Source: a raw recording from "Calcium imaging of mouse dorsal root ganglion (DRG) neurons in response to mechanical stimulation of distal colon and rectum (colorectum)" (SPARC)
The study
The authors image mouse dorsal root ganglia (DRGs) ex vivo, still connected to the colorectum, to characterise how colorectal afferents respond to mechanical and chemical stimuli and which ganglia they lie in.

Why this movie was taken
It is one of many recordings, across mice, ganglia and stimuli, and was not chosen for what it shows. It films the L1 DRG of mouse 20200322 (male, 18 weeks, zymosan group). VGLUT2 sensory neurons express GCaMP6f (brighter when calcium rises); only a small share serve the colon. From the file name, the stimulus is fluid flow along the colorectal lining (mucosal shear); "Lyr1" is unexplained. Onset times are not recorded. Top: widefield fluorescence, reduced in size. Bottom: same field, aligned, each spot's rise over its baseline relative to its surroundings (black none, white 4%), lightly smoothed in space and time. It hides field-wide changes; focus shifts, movement or debris can light it up, and rings or crescents during shifts are probably dust. 175 frames, one in 12 of 2100, over about 35 s (timing inferred from this mouse's other recordings), so brief events can be missed. Scale unknown.

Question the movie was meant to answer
Do any neurons in this ganglion change their calcium signal during mucosal shear, and if so, where and when?

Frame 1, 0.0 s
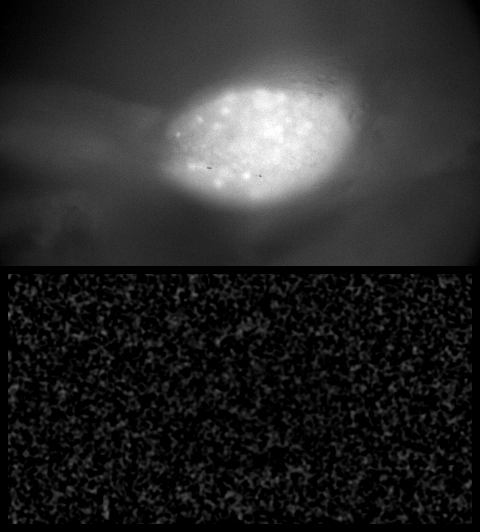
The L1 dorsal root ganglion holds the cell bodies of sensory neurons whose axons split, one branch running to peripheral targets and the other to the spinal cord. A few of these neurons end in the colorectal wall. When flow drags on the lining, mechanically gated channels in those endings should depolarise them. Spikes that travel back to the ganglion and invade the soma open voltage-gated calcium channels there, and GCaMP6f reports the calcium that enters; in other sensory neurons the signal rises within a fraction of a second and decays over about a second or longer. The test is whether mucosal shear drives any L1 soma this way, in an animal from the zymosan group, a treatment used elsewhere to sensitise colonic afferents.

For now the neurons appear to be at rest. The ganglion glows as a compact oval with fainter nerve or root tissue leading away, and a dozen or so somata, mostly toward one end and along the margins, stand out from the haze of out-of-focus cells. Their steady brightness probably reflects high GCaMP6f expression, shallow position or raised resting calcium, so it is not evidence of firing. The baseline-corrected map shows only fine noise, inside and outside the ganglion alike, with no soma-sized rise.

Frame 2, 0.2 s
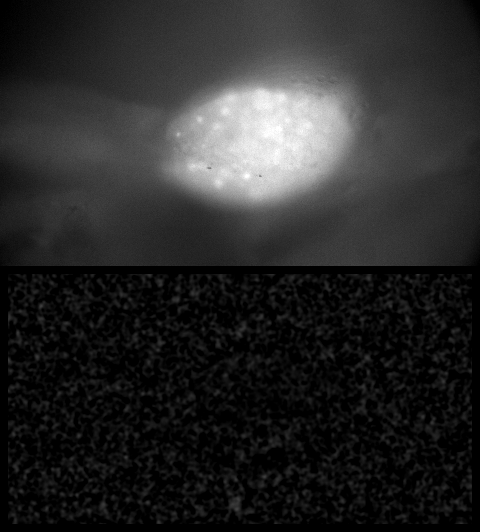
The L1 neurons stay at rest over this fifth of a second. The same somata stand out at the same brightness, and the map holds only fine flicker, slightly weaker than before, with no patch that persists from one frame to the next over a cell body. One faint smudge lies beyond the ganglion's edge, where no somata are visible, so it is not a neuronal response.

A burst of spikes reaching a soma could have begun to lift GCaMP6f in this time, so the flat signal argues against strong new firing in the neurons that can be resolved. It does not exclude a single spike too weak to clear the noise, or activity in deep cells blurred by the widefield haze. Because the onset of flow was not recorded, this quiet could be a pre-stimulus baseline and says nothing yet about sensitivity to shear.

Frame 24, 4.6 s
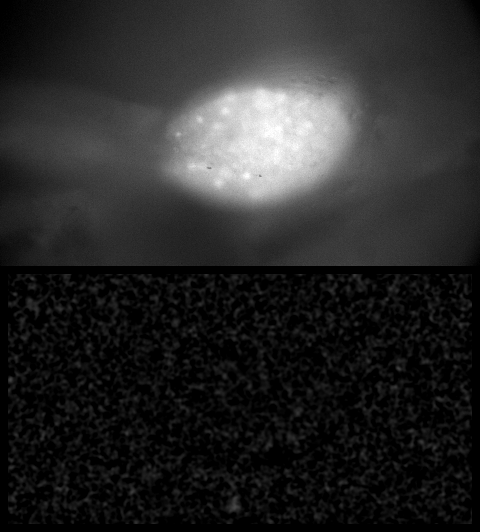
No L1 neuron has mounted a sustained calcium response over these four and a half seconds. The resolved somata keep their brightness, so nothing resembles the maintained firing that a slowly adapting shear-sensitive ending might produce.

Two neurons may be spiking sparsely, however. One compact spot inside the ganglion, near the lower group of bright somata, lifts by about 1% at 0.8 s and again at 3.4 to 3.6 s, at the same place each time. The same spot also brightens at unrelated times in other recordings of this ganglion, so a soma firing occasional spontaneous spikes is likelier than dust. A second faint, round spot, deeper in the ganglion, lifts at 4.2 to 4.6 s and is close to the noise.

A brighter patch at 2.2 to 2.6 s lies at or just outside the ganglion's margin, over no clear soma, so I would not assign it to a neuron. The smudge beyond the ganglion recurs at one place, which fits a fixed non-neuronal source.

The ganglion has not moved, so this may still be baseline, and the weak lifts are then more likely spontaneous than driven by flow.

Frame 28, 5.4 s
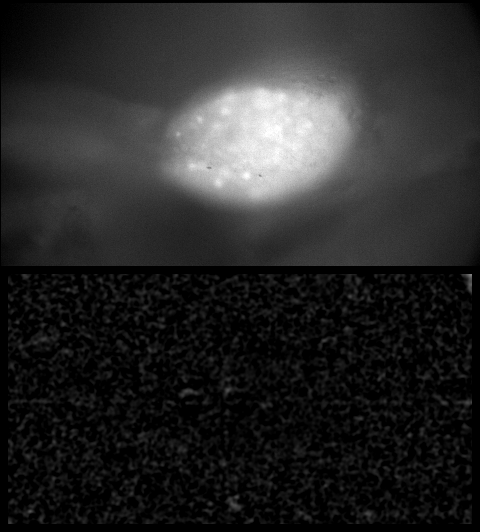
The ganglion has just been pulled, probably because flow has begun to load the colorectum it is still connected to, while its neurons show no calcium response yet. Through 5.2 s the tissue is motionless and the map holds only fine flicker. At 5.4 s the whole ganglion steps sideways by roughly a third of a soma's width, and blank strips open along the field's edges where the image has been realigned. The arc and small patch near the end of the ganglion where somata stand out, and the straight line crossing tissue and background alike, are probably dust and camera pattern showing through that shift, so I would not read them as GCaMP6f rising in somata.

In distension recordings of this same ganglion it steps and holds four times, further each time, as expected for pressure steps passed on through the gut and its nerve. A second shear recording of it also begins to shift at about 6 s. That makes stimulus onset a better reading than chance handling, although no flow record confirms it. A real response should outlast the step as a soma-shaped rise that decays over a second or so.

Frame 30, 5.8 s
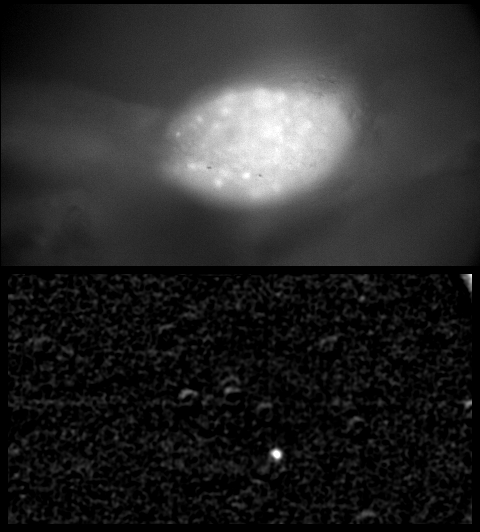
One L1 neuron has probably begun to fire: the first convincing calcium response in this ganglion. A compact, filled, soma-sized spot lies inside the ganglion near its lower margin, apart from the brightest resting somata. It is barely above the noise at 5.4 s, clear at 5.6 s, and at or beyond the 4% ceiling by 5.8 s. It stays in place as it climbs, which fits spikes invading one cell body and calcium entering faster than it is cleared. Smoothing over time blurs the exact onset, and the rise gives no spike count.

The ganglion is still displaced, and faint crescents mark that shift elsewhere. The spot is much stronger and round, and the bright resting somata do not rise with it, so movement alone explains it poorly.

The rise follows the pull within about 0.2 s. In a distension recording of this ganglion a soma at the same place brightens with each of the four pressure steps, most strongly with the last. This neuron therefore probably innervates the colorectum, and flow that loads the gut wall is a likely trigger, though a tug on the nerve remains possible.

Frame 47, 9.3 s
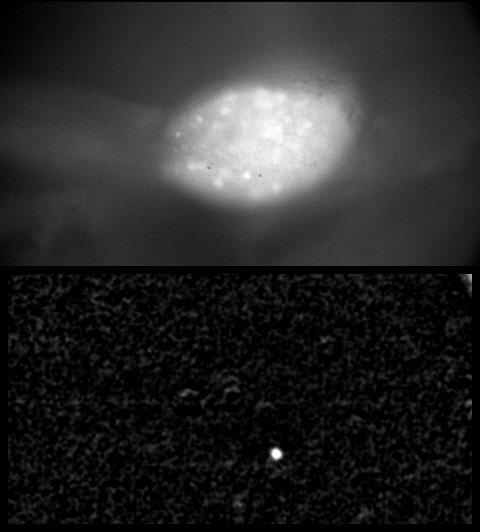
One L1 neuron is holding its calcium high, with an early peak that settles to a lower level, so the earlier rise was not a single brief transient. Its soma brightens by about 14% in the widefield view at 6.4 to 6.8 s, sags to about 9% by 8.0 s, and stays near 10% at 9.3 s; the map's ceiling hides this shape. In this kind of preparation GCaMP6f returns to baseline within 1 to 2 s of a spike [PMC6513768], so the persistence probably means that spikes keep arriving, densely at first and then more slowly, as an ending does when it adapts to a maintained load.

The ganglion follows a similar course. It is pulled furthest, by up to about two-thirds of a soma's width, at 6.8 to 8.0 s, swings to and fro, and then begins to ease back. A pulsatile load on the colorectum that weakens with time would explain both. The crescents fade while the spot remains strong, which further weakens movement as its direct cause.

No other resolved neuron joins in, so the pull did not excite the ganglion broadly. That selectivity suits a rare colonic afferent.

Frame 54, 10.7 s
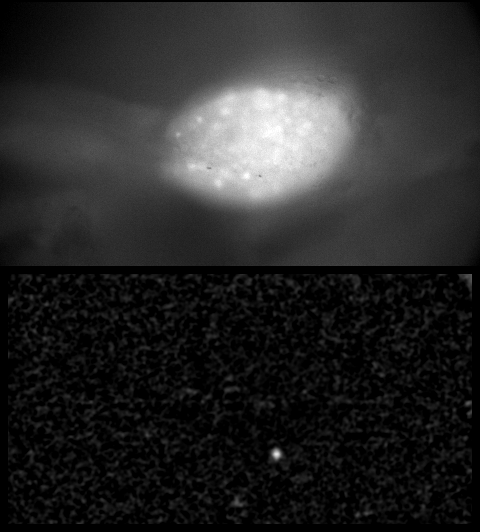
The responding L1 neuron is now firing more slowly, and its calcium falls as pumps and mitochondria remove it faster than spikes admit it. Its soma stays at the map's ceiling until about 10.3 s, then the bright core shrinks, and by 10.7 s even the centre has dropped just below 4%, still well above the noise. In the widefield view the rise over its surroundings drops from about 10% at 9.7 s to 7% by 10.5 s and under 6% at 10.7 s, so the fall is not a product of baseline correction.

The ganglion is easing back toward its starting position over the same period. A weakening load on the colorectum would reduce the drive to a stretch-sensitive ending, and adaptation of the ending would add to the fall. The match does not separate these from the release of a tug on the nerve. The cell has kept its place while the motion crescents fade, and no other resolved neuron has joined in.

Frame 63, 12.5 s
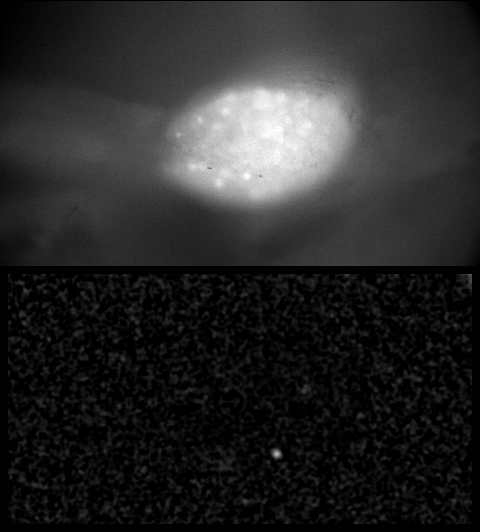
The L1 neuron's calcium has not returned to rest; its fall has stalled and broken into small swings, probably because spikes now arrive one or a few at a time. Its soma dips at 10.9 s, recovers by 11.3 s, dips slightly at 11.7 s, is bright again through 12.1 s and is dimmer at 12.5 s, when it is still far above the background flicker. A cell that was only clearing calcium should fall smoothly. Each recovery lifts the widefield signal by a few percent, and in this kind of preparation a single action potential usually lifts GCaMP6f by more than 3% [PMC6513768], so each could be as little as one spike. Neighbouring bright somata show no matching swings, which makes focus changes a poor explanation.

The signal has now lasted about seven seconds, while the ganglion continues to settle back with small pulses. Continued input from a load that is easing fits best, with a tug on the nerve or chance firing still possible. At 12.5 s a faint smudge appears over a resolved soma deeper in the ganglion, too weak as yet to call a second response.

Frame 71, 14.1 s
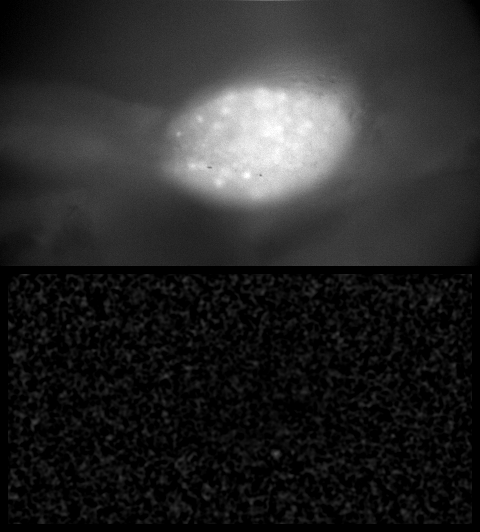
The L1 neuron fires again and then falls nearly silent. From its dip at 12.5 s its calcium climbs back to about the map's ceiling by 13.1 s and holds there at 13.3 s, a larger swing than the earlier wobbles, so a fresh group of spikes is the likelier reading. It then drops steeply, to a faint spot at 13.9 s and only a little above the flicker at 14.1 s.

The fall follows a smooth decay with a time constant of about half a second. A soma that clears calcium this fast could not have stayed bright for seven seconds after one burst, which strengthens the case for repeated firing. Other bright somata do not dim with it, so a focus shift is unlikely.

The ganglion has almost returned to its starting position by 13.7 s, so the strong load on the colorectum has probably passed. Loss of that drive, adaptation of the ending or the end of a spontaneous bout could each have stopped the spikes. The smudge over the deeper soma faded without growing, so there is still only one strong responder.

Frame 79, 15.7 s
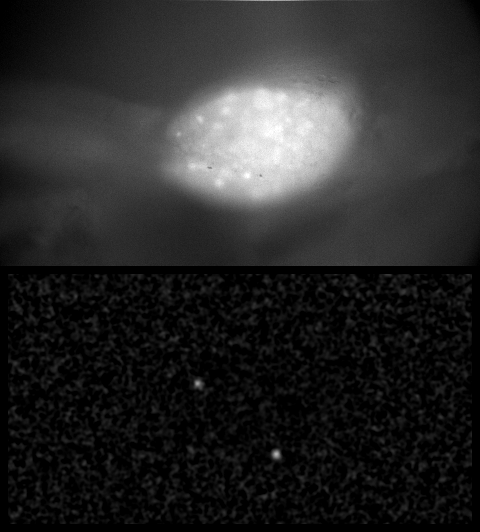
A second L1 neuron has probably begun to fire, and the first has resumed, so its silence was only a pause. The first soma climbs from near the flicker at 14.3 s to a strong signal by 14.7 s, sags through 15.1 s, and is strong again at 15.5 to 15.7 s, though below the ceiling. Such quick rises and falls fit separate spikes or short groups of them, with calcium cleared in between.

The new spot lies over a resolved soma near the opposite margin, toward the end where somata stand out. It is detectable from 14.3 s, reaches a first small peak at 14.7 s, sags a little by 15.1 s, then strengthens through 15.5 and 15.7 s while staying compact and filled.

Both cells rise and dip at about the same times, which suggests a common drive such as pulsatile shear; chance could also align them. The ganglion is now nearly still and other bright somata do not follow, so a shared focus shift is a weak alternative. In the distension recordings of this ganglion no soma at the second site responds, so its target is unknown.

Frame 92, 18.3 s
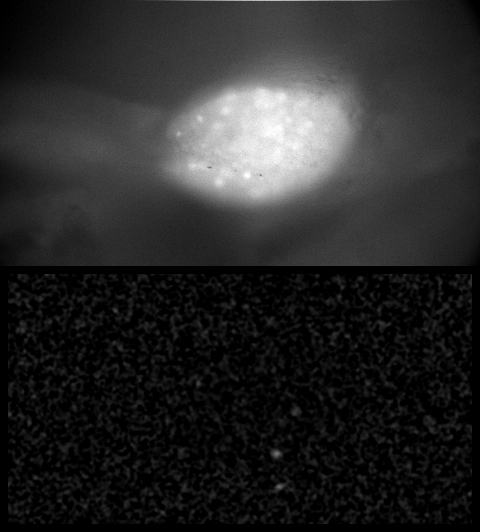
The two responding L1 neurons now part ways, which weakens the shared drive suggested before. The second neuron peaks at about 16.1 s and falls by 17.3 s, lifts slightly at 17.5 to 17.7 s, and is just above the flicker by 18.3 s. A short bout of firing followed by one weaker addition, with calcium cleared over about a second each time, fits this course.

The first neuron is faint at 16.1 s, just when the second is strongest, then climbs to a bright peak by 17.1 s, is bright again at 17.9 s and dims by 18.3 s. Its drops at 16.1 and 18.3 s follow the same half-second decay as its fall before 14.1 s, which fits one cell clearing calcium at a fixed rate between spikes or small groups of spikes. Other bright somata stay flat, so movement is not needed to explain these swings.

A weak, elongated and changing patch appears from 16.1 s just beyond the ganglion's lower margin, over no visible soma, and is probably debris. A faint spot deeper in the ganglion at 18.3 s is too weak to call a response.

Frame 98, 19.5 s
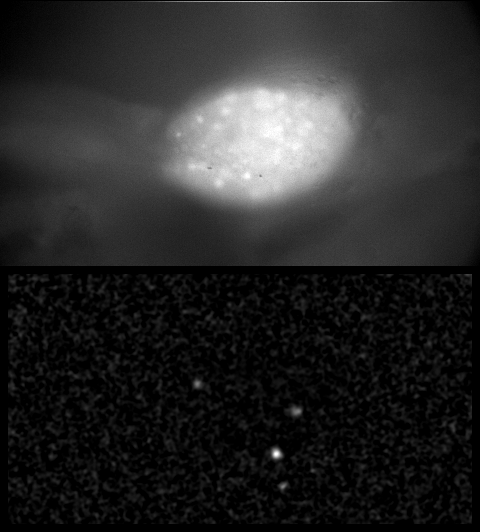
Three L1 neurons are now probably active together, as the faint deeper spot has become a likely third responder. It persists at one place through every frame from 18.3 s, over a weakly resolved soma, and strengthens at 19.3 to 19.5 s. This slow, modest rise fits sparse spiking, or a cell lying deeper and blurred by haze.

The first neuron fires another strong volley: its calcium climbs quickly by 18.7 s and reaches about the map's ceiling by 19.1 to 19.5 s. What appears to be the second neuron's soma, near the opposite margin, lifts from the flicker at 18.5 s and brightens gradually, so its earlier bout was not its last.

This overlap partly revives the shared drive that the last note weakened, though their different time courses also suit independent firing. No motion crescents appear and other bright somata stay flat, so a focus shift is a poor explanation. The patch beyond the lower margin keeps changing shape and position, as debris would. Shear remains unproven as the cause.

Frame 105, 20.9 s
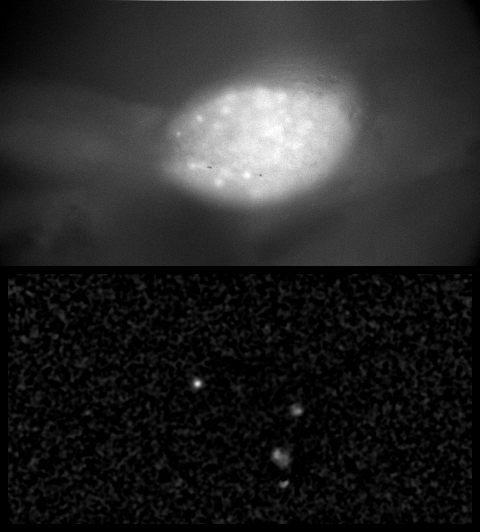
The second L1 neuron is still firing while the first lets its calcium fall, and a fourth cell is probably joining beside the first. The second neuron's signal climbs steadily from 19.5 s to about 20.5 s, then holds near there, as expected if spikes keep arriving. The third stays modest and steady.

The first neuron stays bright through 20.1 s, then drops by more than half by 20.7 s. As it dims, a broader, fainter disc shows against one side of it and strengthens to 20.9 s, with the original spot still distinct at its edge. The disc grows while the first cell fades, which spread light from that cell would not do. In another shear recording of this ganglion, apparently focused at a different depth, a compact soma brightens alone at the disc's position. A deeper neighbour that has begun to fire therefore fits best, its blur coming from lying out of focus.

The opposite trends in the first two neurons argue against a tightly shared drive, though both endings could sense the same flow and adapt differently.

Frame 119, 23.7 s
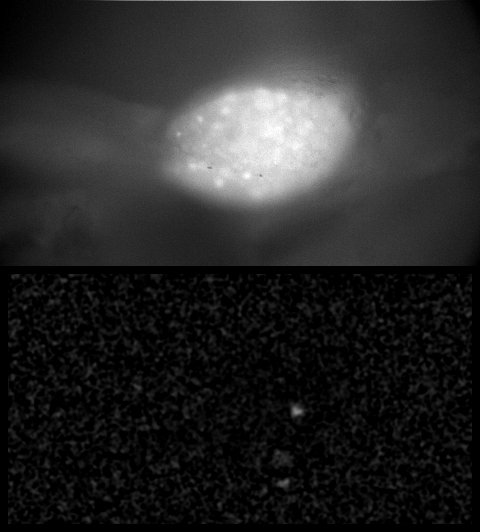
The second L1 neuron has stopped firing and cleared its calcium, while the first fires again before it too goes quiet. The second fades smoothly from 20.9 s to near the flicker by about 22.7 to 23.3 s, with a time constant near 1.4 s, as expected of pumps removing calcium with little new entry or of spikes thinning out.

The first neuron peaks three times, near 21.3, 22.0 and 22.9 s, with dips between, then falls almost to the flicker by 23.7 s. Each rise is a few percent, so it could be one spike or a small group. Its falls keep to a time constant of about half a second and are clearly faster than the second's. The bright somata around it do not swing, so the difference probably lies in buffering, clearance or how abruptly each cell stops firing, rather than in movement.

The disc beside it persists faintly when the first neuron has nearly vanished, which supports a separate fourth soma over spread signal. The third stays active and is slightly stronger at 23.7 s. The neurons are switching off at different times, which suits independent firing or different adaptation to one stimulus.

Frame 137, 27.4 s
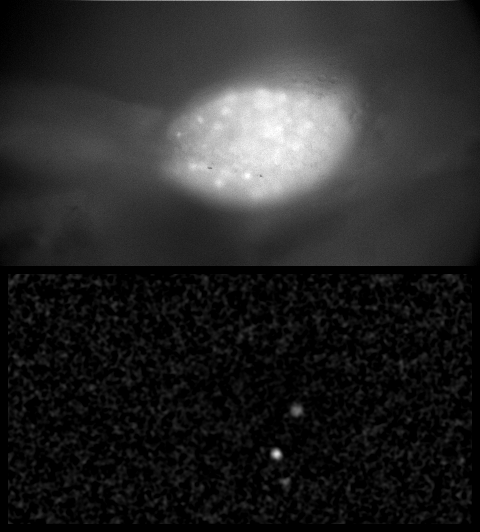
The first L1 neuron keeps firing in separate spikes or short groups, while the third reaches its strongest signal and the second stays quiet. The first neuron's calcium climbs from the flicker at 23.9 s to a bright peak near 24.9 to 25.1 s, falls partway by 25.5 s, peaks again as brightly at 25.9 s, nearly vanishes at 26.8 s, and is bright again by 27.4 s. Calcium is pumped out in the gaps.

The third neuron rises slowly to about 2 to 3% near 26.4 s, then falls by about a third by 27.4 s. That slow course fits low-rate spiking that quickens and then slackens. It bears no relation to the first cell's swings, so a general focus shift is a poor explanation for them.

The faint disc beside the first neuron is gone by 24.9 s and does not reappear when that cell dims at 26.8 s, as expected of a separate neuron that has cleared its calcium.

The ganglion, which had kept up slight pulsing, becomes still at about 27.4 s, which probably marks the end of flow.

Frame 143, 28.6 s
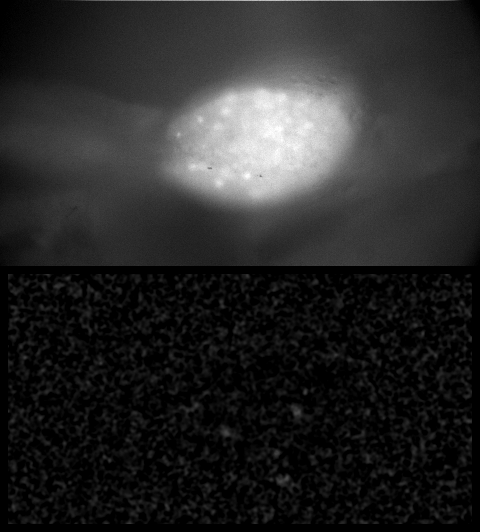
The first L1 neuron ends another spike group and clears its calcium just after the ganglion has become still, and the third is weakening too. The first cell's signal reaches its high point at about 27.6 s, then falls through successive frames almost to the flicker by 28.6 s. The tissue is not moving during this fall, yet it has the same half-second time constant as earlier ones, so it probably shows how fast this soma removes calcium once its spikes stop. In a shear recording from another mouse the ganglion's pulsing also stops near 27.4 s, so loss of flow is a likely reason for the silence.

The third neuron keeps its modest signal until about 28.0 s, then dims but stays detectable, so its low-rate firing has probably slowed. The second neuron remains quiet.

A faint spot appears by 28.0 s among the lower bright somata and persists to 28.6 s. It is the same place that lifted twice before the ganglion first moved, so a neuron that fires sparse spontaneous spikes is the likeliest source.

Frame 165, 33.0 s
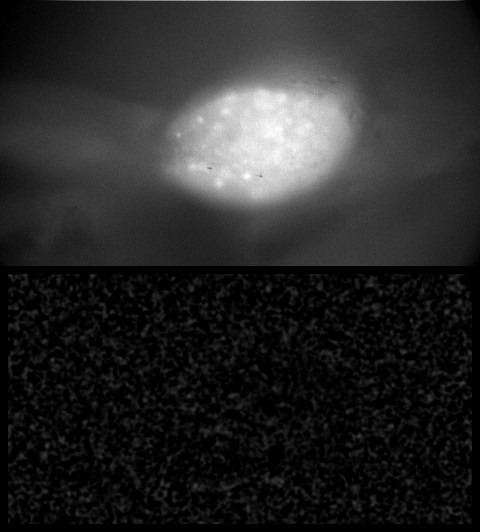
All the responding L1 neurons have now fallen quiet, the first time since about 5.6 s that no soma shows a convincing calcium rise. The first neuron fires no more after its fall at 28.6 s. Its earlier pauses lasted about a second or less, so more than four seconds near the flicker suggests that its bout has ended. The third fades by 29.6 s, lifts once more to about 1% at 30.2 to 30.6 s, then dies away over the next two seconds and is lost by 32.8 s, as expected if one or a few late spikes arrive and pumps then restore resting calcium. The second stays silent.

The faint spot among the lower bright somata has faded by 29.4 s, in keeping with sparse firing. The weak, shape-changing patch beyond the lower margin outlasts the neurons, which supports debris.

The ganglion is motionless throughout, so the first neuron's silence probably reflects the end of flow. The third neuron's late lift comes without any movement, and in another shear recording a soma at its place fires strongly after the ganglion has become still, so its activity looks less tied to the stimulus.

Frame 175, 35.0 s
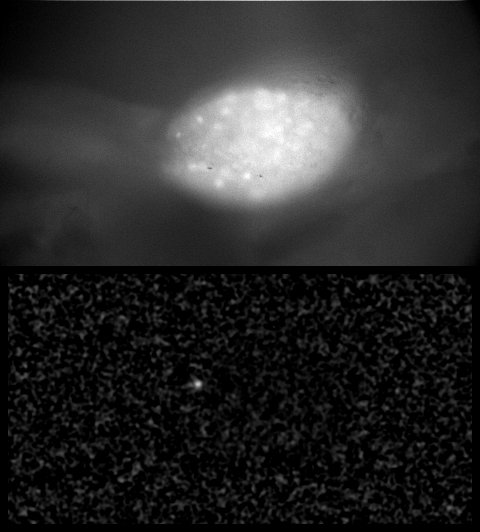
One L1 neuron has probably started firing again although the ganglion is completely still, so this late firing is more likely spontaneous than driven by flow. A compact spot is just detectable at 34.2 s, is clear at 34.6 s and is strong by 35.0 s, over a resolved soma near the margin opposite the first neuron. Its place matches the second neuron, silent since about 23 s, and the climb fits new spikes. The flicker also grows everywhere at 35.0 s, probably because less smoothing is possible at the recording's end, so the last step may be exaggerated. Neighbouring bright somata stay flat. The first and third neurons remain quiet.

The recording closes before any decay. Three neurons probably changed their calcium clearly, with a fourth likely beside the first, at different times and in different patterns. The first fired mainly while the colorectum was probably being loaded; the second now shows that firing also occurs without any sign of that load.

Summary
Spikes that reach the soma of a DRG neuron open calcium channels there, and GCaMP6f reports the calcium until it is cleared. Most resolved L1 neurons stayed flat, while three probably fired, each with its own pattern. The ganglion was still until 5.2 s, was pulled with strong pulses that eased by about 13.7 s, pulsed slightly until about 27.4 s, and was then still; the pull was probably passed on from the colorectum. The first neuron rose at 5.6 s, within about 0.2 s of the pull, peaked near 14% at 6.8 s, settled as the pull eased, and fell after 13.3 s. It then rose and fell by a few percent at a time until 28.6 s, each rise perhaps one or a few spikes. The second, near the opposite margin, was active from about 14.3 to 23 s, and again from 34.2 s. The third, deeper in the ganglion, rose weakly from 18.3 s, was strongest near 26.4 s and faded by 32.8 s. A disc beside the first, at about 20.3 to 24 s, was probably a fourth neuron, deeper and out of focus. A fifth spot, at 0.8, 3.5 and 28.2 s, probably marks sparse spontaneous spikes.

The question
Yes, some neurons changed their calcium signal: the first is clear at 5.8 s, the first and second together at 15.7 s, the third at 23.7 s, and the second's site again at 35.0 s. Their compact, filled shape, fixed positions and separate time courses, and the flat bright somata around them, make movement a poor explanation. The first neuron is the best candidate for a response to the stimulus. It began with the pull, followed its course to about 13 s, and fell silent within about a second of the last pulses. A soma at the same place also answers all four steps in a distension recording of this ganglion, so it probably serves the colorectum. Whether shear itself excited it is not settled, because flow also seems to stretch the gut or pull the nerve, and flow times are missing. The second and third are not tied to the stimulus: they started long after the pull, did not respond at their places in the distension recording at this focus, and were also active when the ganglion was still.

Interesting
1. The first neuron follows both flow and distension. Afferents sensitive to both stretch and mucosal touch are reported only in the pelvic pathway in mice [PMC6288476], whereas L1 is splanchnic, so flow may have excited a stretch-sensitive ending by raising wall tension. Confidence is moderate. Logged pressure, flow at constant pressure and mucosal stroking would separate these.

2. The first neuron's signal fell with a time constant of about half a second every time, including after the ganglion became still; the second's took about 1 to 1.4 s. They may differ in calcium clearance, buffering or how abruptly firing ends. I am fairly sure of the difference, less so of its cause. Evoking identical spike trains by nerve stimulation, then identifying each cell type, would test this.

3. The disc beside the first neuron grew as that cell dimmed. In another shear recording, apparently at a different focal depth, a compact soma lit alone at its place, so it is probably a separate cell. It could have its own drive or be excited by its neighbour: colonic inflammation increases coupling between some DRG neurons [PMC4602093]. Confidence in a separate soma is moderate, in coupling low. Gap-junction blockers with stimulation of the first cell would test it.

